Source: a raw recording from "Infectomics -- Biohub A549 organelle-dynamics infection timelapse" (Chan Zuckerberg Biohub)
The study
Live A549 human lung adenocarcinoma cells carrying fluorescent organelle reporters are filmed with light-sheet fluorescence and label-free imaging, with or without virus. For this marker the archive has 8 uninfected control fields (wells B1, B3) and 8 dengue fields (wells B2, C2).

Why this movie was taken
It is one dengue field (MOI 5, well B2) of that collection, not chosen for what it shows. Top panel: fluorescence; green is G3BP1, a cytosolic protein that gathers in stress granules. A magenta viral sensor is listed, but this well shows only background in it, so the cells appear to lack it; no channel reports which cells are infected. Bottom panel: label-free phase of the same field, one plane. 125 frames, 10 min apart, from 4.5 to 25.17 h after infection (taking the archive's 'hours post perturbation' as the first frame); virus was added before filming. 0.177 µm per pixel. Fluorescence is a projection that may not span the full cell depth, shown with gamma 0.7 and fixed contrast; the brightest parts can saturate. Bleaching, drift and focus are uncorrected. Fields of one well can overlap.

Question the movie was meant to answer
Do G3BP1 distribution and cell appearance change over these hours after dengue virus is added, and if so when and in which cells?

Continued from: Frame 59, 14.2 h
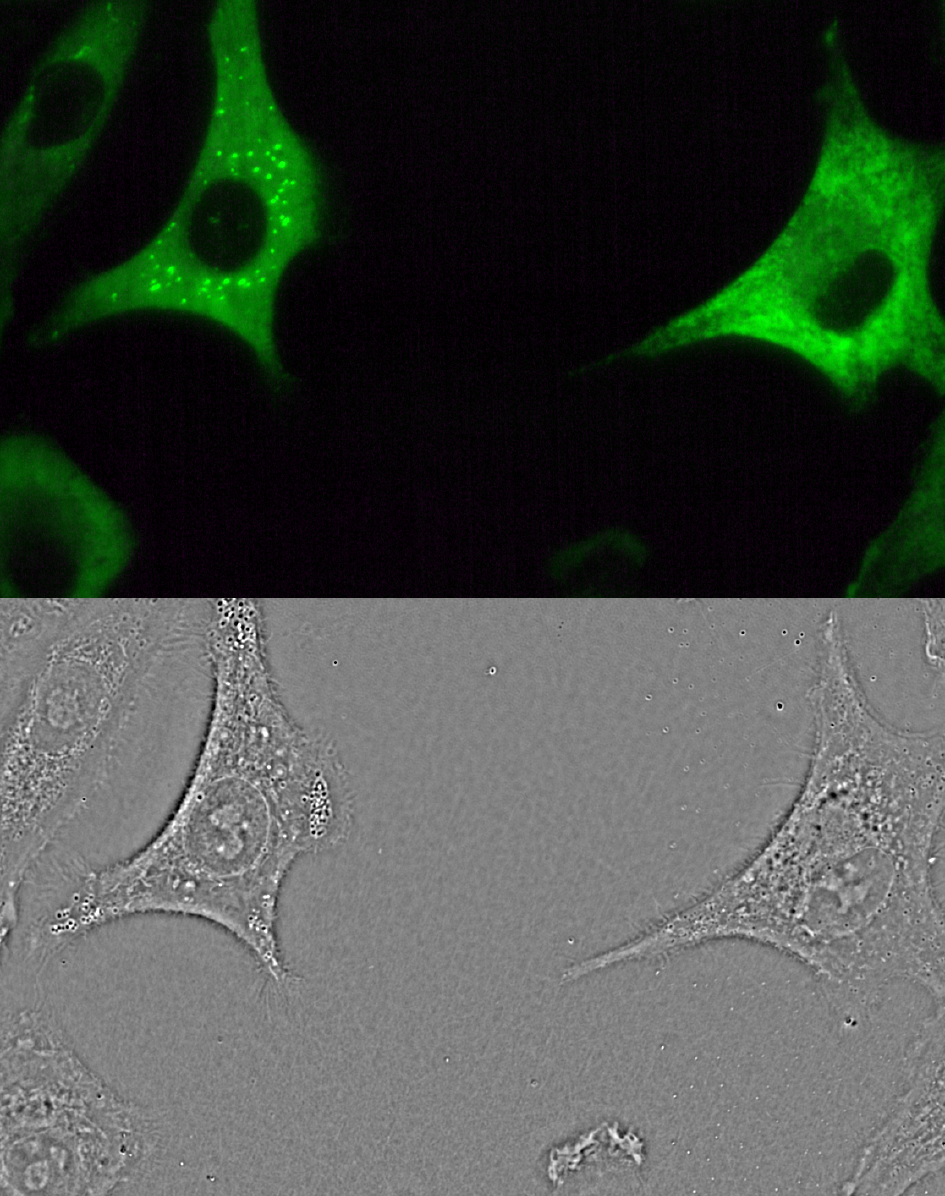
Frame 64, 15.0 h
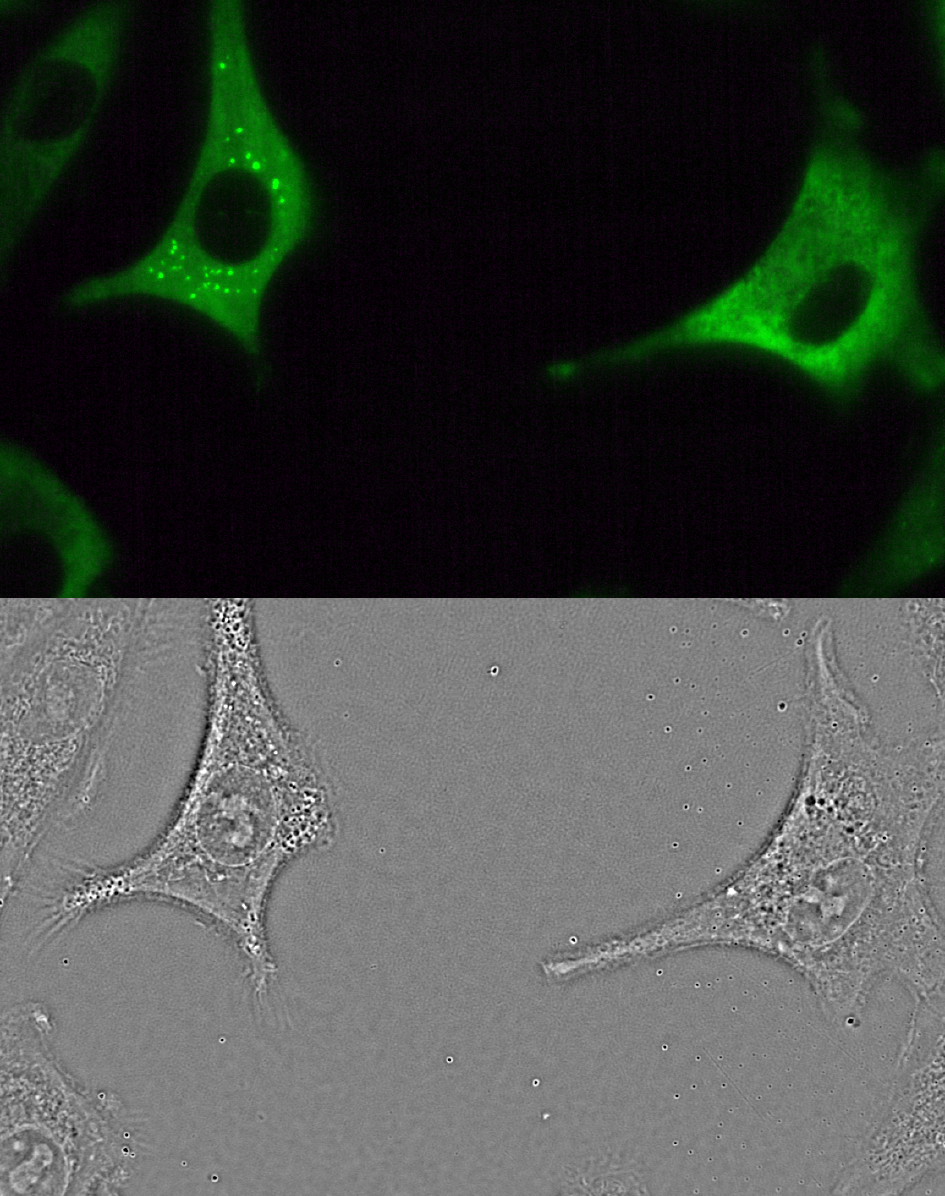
The central cell keeps its G3BP1 condensates for more than three hours, while the upper-left neighbour loses its own, so the two stress-granule responses differ in duration. In the central cell distinct foci remain around the nucleus and in the lower cytoplasm at every time point; slightly fewer by 15.0 h may be depth. The neighbour's puncta are gone by 14.5 h, when its edges are as sharp as at 13.5 h, so this is probably genuine disassembly after one to two hours, as expected if eIF2α is dephosphorylated and translation resumes. It stays spread.

The central cell's margins draw in slightly: the arm toward the neighbours narrows and pulls back a few micrometres, leaving a fan of probable retraction fibres. A lobe at the free corner rises by 14.3 h and soon collapses, and the vesicle row there loosens toward the nucleus. Mild contraction fits, not rounding or death.

The far-side cell still forms no comparable granules. Its tapered arm becomes blunt and advances about 3 µm. The G3BP1 patches along it at 14.5 h, and the knob that then persists at its tip, match folds in phase, so they are probably small ruffles. At 15.0 h a few tiny puncta dot the lower-right cell. Infection remains unmarked.

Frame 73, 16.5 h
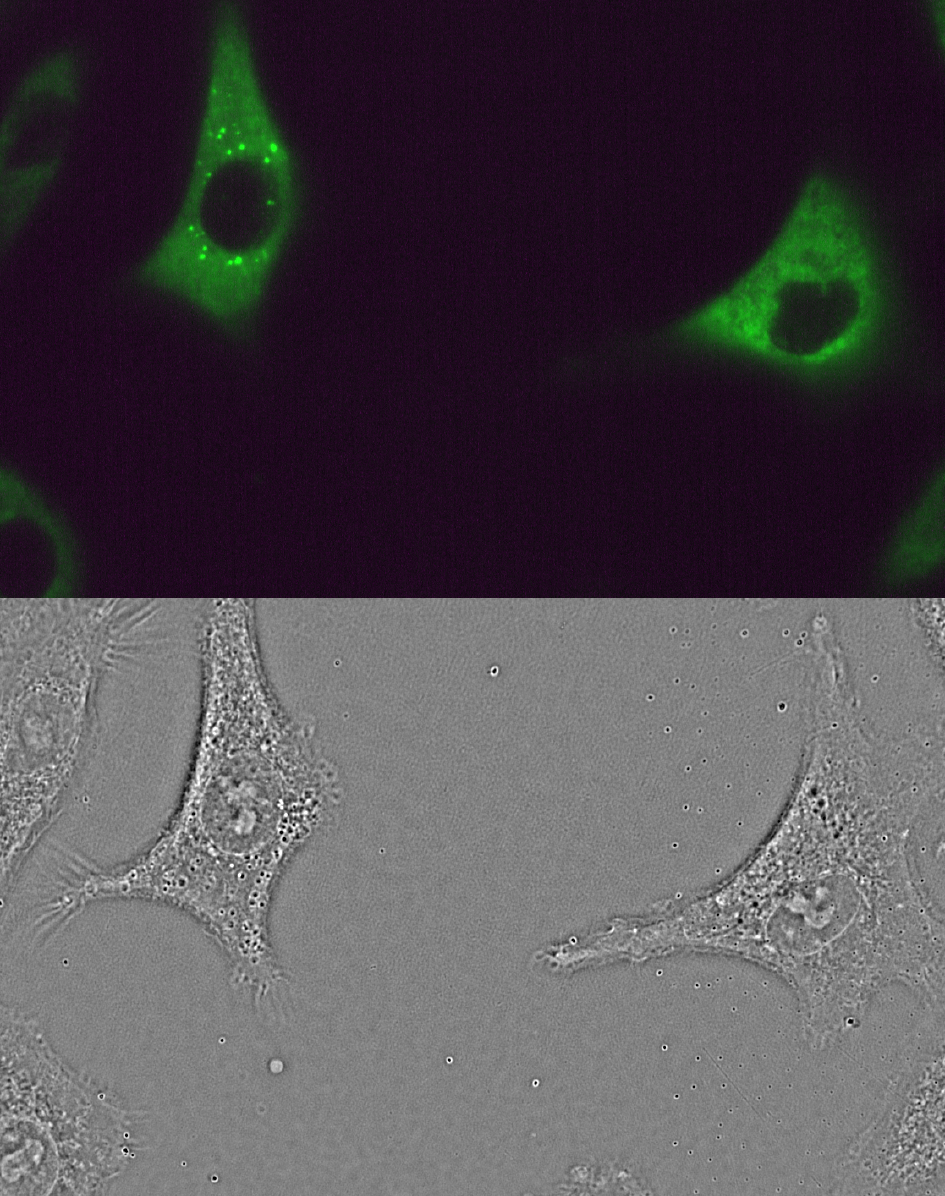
The central cell still maintains its G3BP1 condensates nearly five hours after they appeared, so whatever is stalling translation has probably not resolved. In other work, some virus-infected cells cycle granules on and off; here foci ring the nucleus throughout, without a clear granule-free phase. They look fewer by 16.5 h, but the arms fade from fluorescence while phase shows them spread, so the plane is probably higher and disassembly is unproven. Its refractile vesicles, previously packed at arm tips, spread through the lower cytoplasm, probably by inward microtubule transport, though focus may exaggerate this.

Responses elsewhere are weaker and briefer. Small puncta in the lower-right cell last from 15.0 to about 16.0 h and are gone by 16.3 h, and the lower-left cell shows only a few faint ones near 16 h; depth may contribute to both. The upper-left neighbour stays free of clear granules as it pulls back its edge, leaving probable retraction fibres. The far-side cell also remains without granules. Its lower corner raises a ruffle by 15.8 h that curls at 16.0 h and is gone by 16.2 h, while its long arm stays anchored. Viral-sensor background also rises over empty substrate, so infection remains unmarked.

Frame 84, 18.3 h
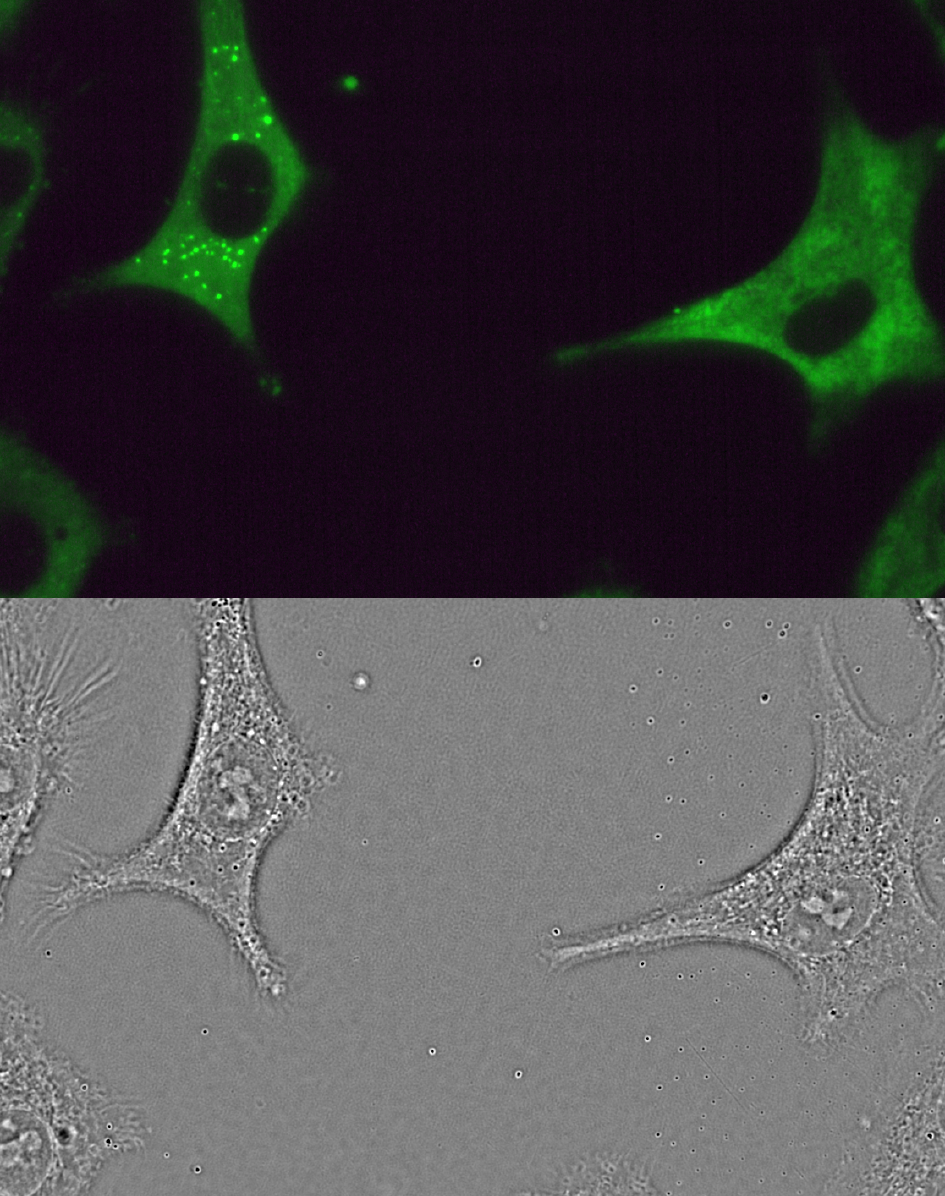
The central cell keeps its G3BP1 condensates for more than six and a half hours, so the stress response is still unresolved, and the upper-left neighbour now re-forms its own. Granule-free since about 14.5 h, that neighbour shows bright puncta around its nucleus from 17.8–18.0 h as it withdraws over retraction fibres. It was also clear at 17.3 h with its edge in focus, so depth is an unlikely cause and a second round of assembly fits best.

In the central cell, as the imaging plane returns from high in the cell at 16.8 h toward its spread base, a dense cluster of foci reappears below the nucleus and more along the arms. The apparent loss at 16.5 h was therefore mostly depth. The cell remains adherent, but its lower extension thins and lengthens, with a knobbly tip.

The far-side cell's base is sharp by 18.0 h and lacks scattered granules; one small spot at 18.3 h is not enough to call a response. Its upper margin becomes concave, opening a gap beside its neighbour.

The lower-left cell raises a crumpled ruffle at 17.5 h. By 17.7 h a round vacuole lies inside, then sits nearer the nucleus and looks smaller. It excludes G3BP1, so it is probably a maturing macropinosome. Infection remains unmarked.

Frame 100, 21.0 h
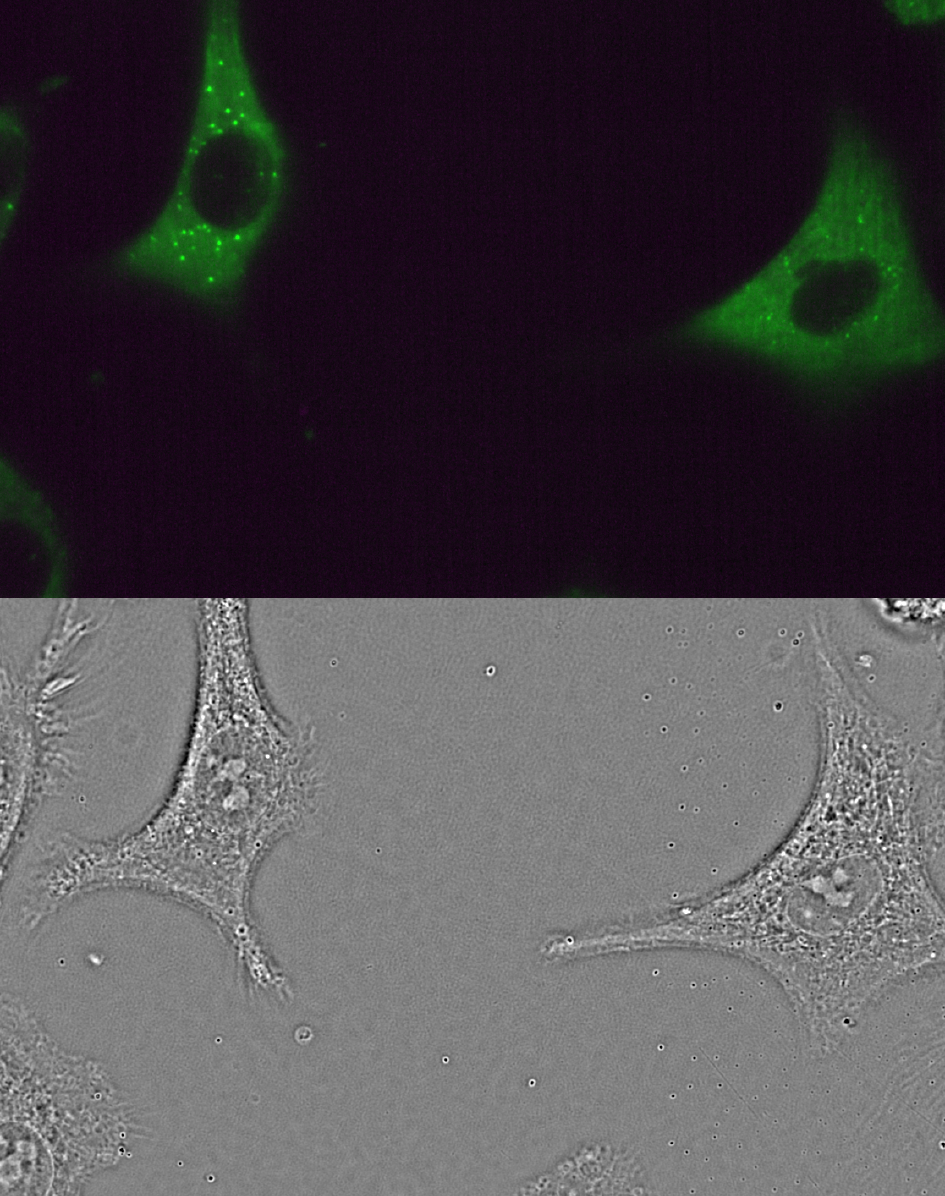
The far-side cell, granule-free at similar depth through most of the movie, now mounts its own G3BP1 condensation response, about seven hours after the central cell. The onset is abrupt: its cytoplasm is smooth at 18.7 h, and by 18.8 h many small foci dot it. They persist, and by 20.2 h some around the nucleus are larger and brighter, as in the central cell, which fits fusion or growth of stress granules after translation initiation stalls. Fewer and fainter foci at 21.0 h coincide with the arm vanishing from fluorescence while phase shows it extended, so disassembly is unproven.

The lower-right cell, granule-free since about 16.3 h, shows puncta again from about 19.3–19.5 h, larger than before, until it withdraws over probable retraction fibres. The upper-left neighbour keeps its re-formed foci in the part still visible. This staggered onset fits infections reaching a PKR-activating RNA load at different times, but accumulating culture or imaging stress could do the same; infection remains unmarked.

The central cell keeps its foci beyond nine hours and stays adherent, so prolonged condensation has not visibly led to death.

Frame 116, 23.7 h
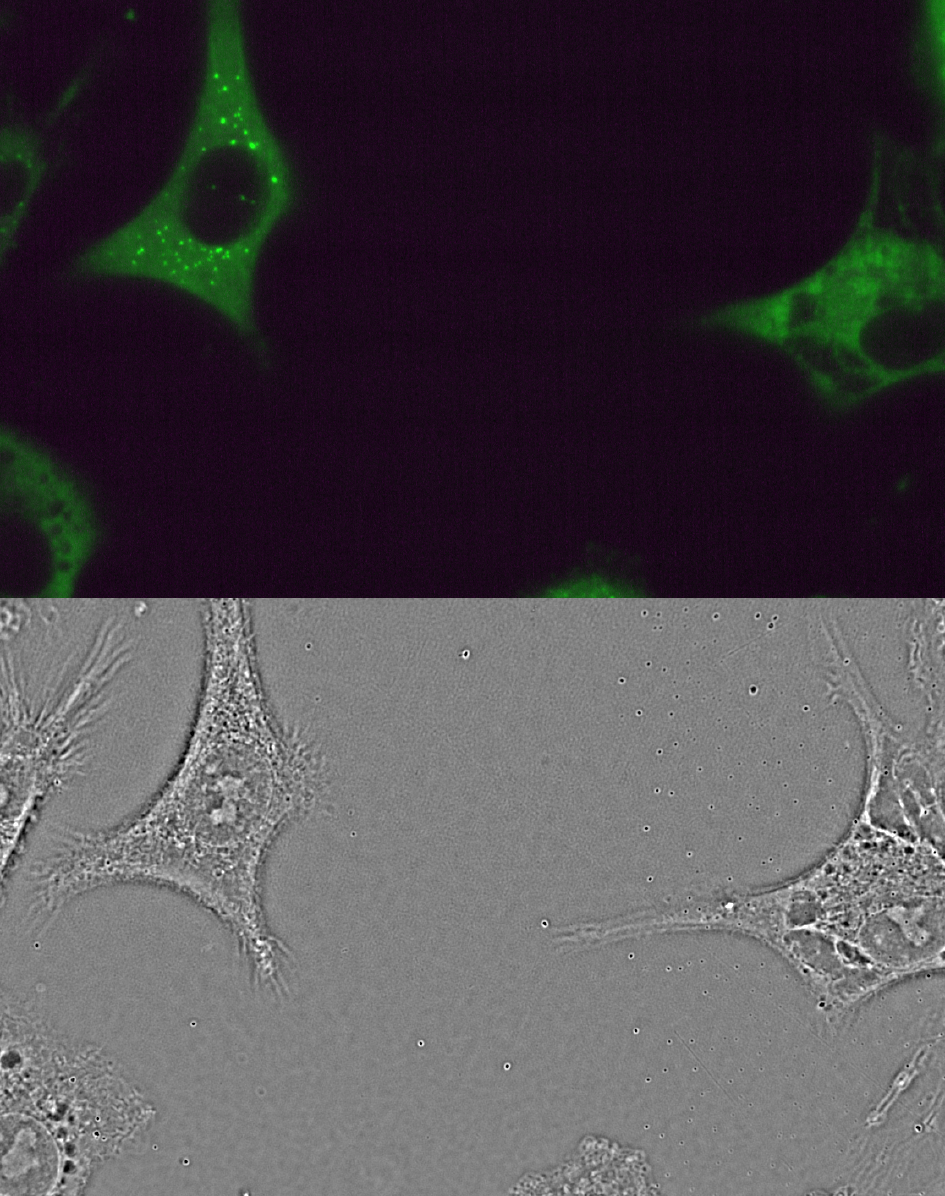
The far-side cell is undergoing a severe internal change: its stress-granule-like foci fade and its cytoplasm vacuolates. The foci thin out through 21.5 h and few are clear by 22.0–22.3 h. Dark clefts appear in phase by 21.8 h, and G3BP1-excluding spaces then enlarge between 22.3 and 23.2 h, leaving thin cytoplasmic strands between them. Swollen ER or endolysosomes are plausible, although some gaps may be thinned sheet rather than membrane-bound vacuoles. Its upper side contracts to a narrow tether and its nucleus moves away from the open area, while the long arm stays attached.

The central cell's foci remain bright, so this may be genuine disassembly, though a local depth difference is possible. The upper-left neighbour earlier lost and regained foci without vacuolating, so granule loss alone does not mean a dying cell; recovering translation and a failing or virus-remodelled cell both remain possible, and no marker separates them.

The lower-left cell also shows several G3BP1-excluding vacuoles by 23.7 h, without clear granules, so vacuolation need not follow granule assembly. The central cell remains spread, without comparable vacuoles, after twelve hours of condensation.

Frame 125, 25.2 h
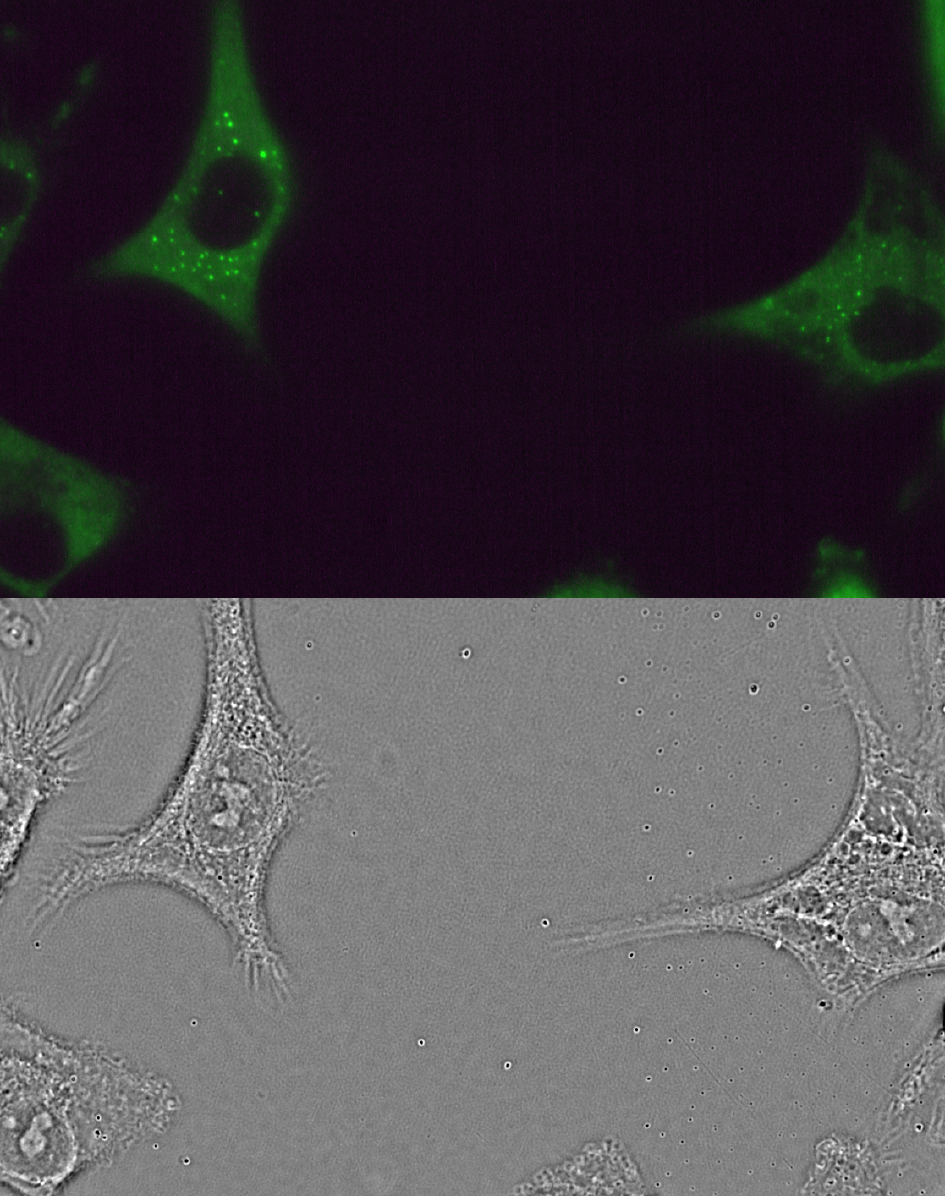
The far-side cell assembles G3BP1 granules a second time, so its response comes and goes. Its cytoplasm is smooth at 24.2 h, but foci begin to show at 24.3 h, many small ones dot it by 24.5 h, and they persist, with fewer, brighter ones near the nucleus by 25.2 h. The central cell's foci stay visible throughout, so depth alone is an unlikely cause, and the upper-left neighbour earlier went through a similar loss and return. In hepatitis C virus-infected cells treated with interferon, granules assemble and disassemble repeatedly as GADD34, an eIF2α phosphatase subunit, counteracts eIF2α phosphorylation (PMC4996823); something similar is possible here. The large clefts also shrink, which fits recovery better than failure.

The lower-left cell's vacuoles become fewer and larger by 24.2 h, probably by fusion, and are gone from phase by 25.2 h while it spreads a broad sheet. Its vacuolation was therefore reversible, perhaps macropinocytic.

The central cell ends spread, with condensates 13.5 hours after onset. Responses differ in timing and persistence between cells, but infection remains unmarked, so dengue as the cause is unproven.

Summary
G3BP1 reports whether mRNAs are being translated or held in stress granules: it stays dispersed while initiation runs and condenses with released mRNAs when initiation stalls. From 4.5 to 11.5 h these A549 cells crawled with diffuse G3BP1. Fronts ruffled, advanced at about 1.1–1.4 µm/min and collapsed, and the far-side cell repeatedly repolarised, later extending an arm along its old retraction fibre.

At 11.7 h the central cell formed many small cytoplasmic foci, which became fewer and larger by 12.2 h and lasted to 25.2 h. The upper-left neighbour, smooth at 12.3 h, formed foci by about 13 h, lost them by 14.5 h and re-formed them from 17.8–18.0 h. The lower-right cell held small puncta at 15.0–16.0 h and larger ones from about 19.3–19.5 h. The far-side cell stayed granule-free until 18.8 h. Its foci faded to few by 22.0–22.3 h, it vacuolated (21.8–23.2 h), and it assembled new ones from 24.3–24.5 h as the large clefts shrank. The lower-left cell formed and lost vacuoles with at most a few faint puncta. No cell followed in view visibly died. PKR sensing dengue RNA and phosphorylating eIF2α is a plausible cause, but was not measured.

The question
The movie answers this largely. G3BP1 distribution changes, at different times in different cells: from 11.7 h in the central cell (still diffuse at 9.5 h, punctate at 12.7, 15.0 and 25.2 h), about 13 h in the upper-left neighbour, about 15 h in the lower-right cell, and 18.8 h in the far-side cell (only mottled at 15.0 h). The lower-left cell stays essentially diffuse. Appearance changes less consistently, with late, reversible vacuolation in two cells.

Comparison fields support a link to the virus. In two uninfected fields filmed the same way, G3BP1 stays mostly diffuse to the end, without comparable cell-wide granules. Two other dengue fields gain granules, from about 13.5–14 h in the same well and mainly from 16–18 h in another, where the viral sensor also brightens in nuclei. Long imaging alone is therefore an unlikely cause. Which cells here are infected remains unknown, so no single response can be assigned to dengue. Depth shifts make exact foci counts unreliable, and overall dimming may be bleaching.

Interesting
1. The central cell holds granules for 13.5 h, while the far-side and upper-left cells lose and re-form them, and the lower-right cell probably does too. Different balances of PKR and GADD34, or viral load, could explain this; granules oscillate in hepatitis C infection through GADD34 (PMC4996823). I am confident that timing differs, and moderately confident of cycling. Z-stacks with a translation reporter, PKR or GADD34 loss, and end-point dengue RNA staining would test it.

2. The far-side cell's vacuoles enlarge after its granules fade, then shrink around reassembly. ER swelling and recovery could link the two, but coincidence is as likely: the upper-left cell cycles granules without visible vacuoles, and the lower-left cell vacuolates without clear granules. ER, endosome and dextran labels would identify the vacuoles and test macropinocytosis.

3. The central cell's refractile vesicles, abundant at 4.5 h and packed at its free corner at 15.0 h, are sparse by 25.2 h. If they are lipid droplets, they may have been consumed; dengue-induced autophagy depletes droplet triglycerides in other work (PMC3185800). Confidence is low because phase shows one plane. Neutral-lipid dye and autophagy inhibition, in infected and control cells, would test this.

